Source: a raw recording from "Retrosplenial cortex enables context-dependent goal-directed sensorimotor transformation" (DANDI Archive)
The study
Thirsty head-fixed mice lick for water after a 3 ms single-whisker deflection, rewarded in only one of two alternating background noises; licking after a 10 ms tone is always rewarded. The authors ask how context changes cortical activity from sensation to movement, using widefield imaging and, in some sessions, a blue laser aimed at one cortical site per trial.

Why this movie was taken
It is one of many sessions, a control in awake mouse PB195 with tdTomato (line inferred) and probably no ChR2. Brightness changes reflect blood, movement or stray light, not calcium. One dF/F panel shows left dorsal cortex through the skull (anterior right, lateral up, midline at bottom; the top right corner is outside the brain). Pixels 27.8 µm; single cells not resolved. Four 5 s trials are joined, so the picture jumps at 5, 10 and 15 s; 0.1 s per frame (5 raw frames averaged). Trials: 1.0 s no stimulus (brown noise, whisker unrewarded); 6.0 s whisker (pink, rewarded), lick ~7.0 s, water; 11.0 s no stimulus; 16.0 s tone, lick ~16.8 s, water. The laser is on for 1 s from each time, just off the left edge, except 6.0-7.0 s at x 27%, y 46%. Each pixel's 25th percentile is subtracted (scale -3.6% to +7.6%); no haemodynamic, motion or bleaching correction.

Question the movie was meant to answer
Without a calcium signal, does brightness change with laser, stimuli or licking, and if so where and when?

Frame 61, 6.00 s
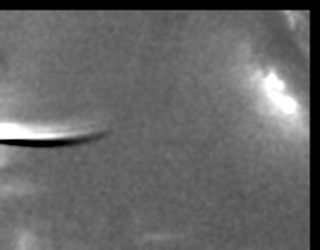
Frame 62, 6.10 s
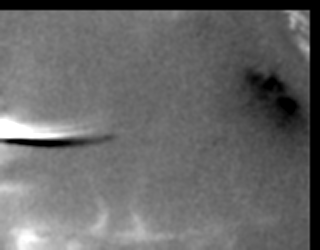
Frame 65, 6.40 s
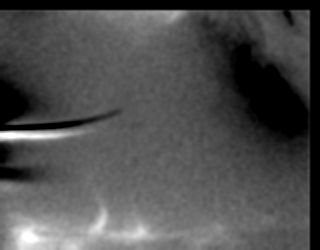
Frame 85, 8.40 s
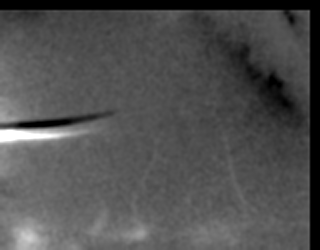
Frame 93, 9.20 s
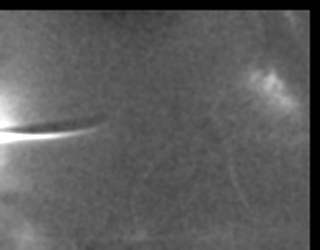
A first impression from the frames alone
Whisker and tone are both followed by a two-step movement pattern that begins within about 0.1 s, long before licking. Seen: in the 6.0 and 16.0 s averages the rim brightens and the border patch starts to weaken. By 6.1 and 16.1 s the patch is dark and midline vessels are bright. By 6.3-6.4 and 16.3 s the patch has expanded and the posterior edge darkens. The licks come at about 1.0 and 0.8 s. Two sensory modalities probably trigger one fast face or jaw programme. Learned preparation, orienting, startle and a response to laser onset remain possible. If it occurs mainly on trials leading to reward, it could imitate context-dependent cortical activity.

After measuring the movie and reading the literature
Rewarded cues trigger fast movement before the lick
In two mice whose fluorescence should not report nerve activity, all six whisker or tone trials that led to a detected lick changed brightness at the skull edge and midline within about 0.2 s, probably because the mouse began to move long before its tongue reached the spout.

Untested first: no face video, naive mice or unaveraged frames were available, so which body part moves and whether the response is learned are inferences.

What is seen is a fast, lasting change at the skull edge and midline after cues that lead to licking. It occurred in 6 of 6 lick trials in two mice, 0 of 5 unrewarded whisker trials, 0 of 8 no-stimulus laser trials and 0 of 332 overlapping random windows, by a rule set after seeing the traces. In the main movie, rim and patch begin to change within 0.1 s, the midline in the next 0.1 s, and the dark area spreads by 0.4 s; detected licks come at about 1.0 and 0.8 s. Whisker and tone give nearly one map (r 0.99 on unclipped pixels).

Details of the first reading narrow. A change in the first 0.1 s was absent in 3 of 3 trials of the second mouse; 'within about 0.2 s' holds in 6 of 6, weakly in one. A plateau or rebound between steps appears in 4 of 6. Posterior darkening appears only in the main movie (0 of 4 elsewhere).

The best account is movement: calcium is excluded if the inferred label is right, blood is too slow, and the main movie changes first outside the brain. A brief reaction followed by sustained lick preparation fits, but the brief half rests mainly on one unrewarded whisker trial (r 0.95, a third of the strength, one bin). Several measurements oppose a simple lick-preparation story. A tone trial scored no-lick shows the whole flip. One of two whisker misses fell steeply, the other did the opposite, and a no-stimulus trial in that clip fell too. Spontaneous and no-stimulus transients share the map (r 0.77-0.93). Rewarded and unrewarded trials come from different clips, and the second mouse's unrewarded clip is restless.

Processing could not have created the flip: joins lie 1 s before the cue in main, the clock checks out, and the 25th-percentile subtraction is a constant per pixel. It does matter for appearance. Clipping exaggerates the second step, 0.1 s averaging hides the exact onset, and the excerpt of four trials per clip limits every count.

Most of the biology is in the source paper: jaw opening at 103 ms and spout contact at 370-418 ms. Related papers describe preparatory jaw and sound-evoked movements. What is left is the optical imprint. It reaches the retrosplenial position after 0.1 s in the first mouse, less clearly in the second: a caution for later time points, not a challenge to the early result.

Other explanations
1. Laser or galvo onset alone (5%): 0 of 8 no-stimulus laser trials show the sustained flip. Against dismissing it wholly: main 1.0 s and PB198 1.0 s show small or brief transients with similar maps (r 0.84; r 0.93), so a small laser or trial-onset part remains possible.
2. Startle or orienting to any stimulus as the whole story (20%): predicts equal flips to unrewarded whisker; 0 of 5 were sustained, 1 of 5 clearly brief. For it: the no-lick tone and one whisker miss moved. Stimulus salience could explain tone but not the rewarded-unrewarded whisker gap, which rests on few trials.
3. Learned lick preparation only (15%): fits 6 of 6 lick trials; the brief unrewarded and spontaneous versions and the no-lick tone argue against it as the only cause. An undetected lick would rescue it. Learning cannot be tested.
4. Haemodynamics (under 5%): faster than 0.2 s and, in main, first seen outside the brain; a slow blood part may add later.
5. Laser leakage (under 5%): same map with the laser on cortex or off-brain.
6. Processing artefact (under 5%): see full report.

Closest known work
Nearest: PMC13313688 (source, opened by passages). Same: jaw opening near 0.1 s, hundreds of ms before spout contact, same stimuli and laboratory. Differs: face video, not brightness in calcium-insensitive images. Left as new: only the optical imprint of that movement, with its counts, in two mice.
PMC8285666 (opened by passages): preparatory tongue and jaw movements grow with learning, occur in hits, are absent in misses and correct rejections, and correlate with widespread delay activity. Different task, imposed delay.
PMC6859494 (opened by passages): whisker and tone licking; small preparatory jaw movements without spout contact, relevant to the no-lick tone trial.
PMC9905016 (opened by passages): sounds evoke stereotyped uninstructed movements, some startle-like under 50 ms, that account for activity in visual cortex. Passive mice, sound only.
PMC11543908 (abstract only): laser light can evoke responses without opsin.

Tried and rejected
A midline dip just before the stimulus in main was not consistent elsewhere. Laser-spot clock test was uninformative in tdTomato movies; the calcium movie worked. The no-lick tone trial had the laser near the patch, but matches the tone-lick trial with the off-brain laser (r 0.98). Rim brightening as a first sign and posterior darkening did not repeat. PB198's unrewarded clip moves continuously (patch one-frame SD 36) and its patch starts near the dark floor, so its absences are weak. PB189's clip has a different mouse, label and scale, and moves little. rec_16214269 has 0.15 s frames. Naive mice, face video, unaveraged frames and rewarded-versus-unrewarded whisker within one session could not be tested.

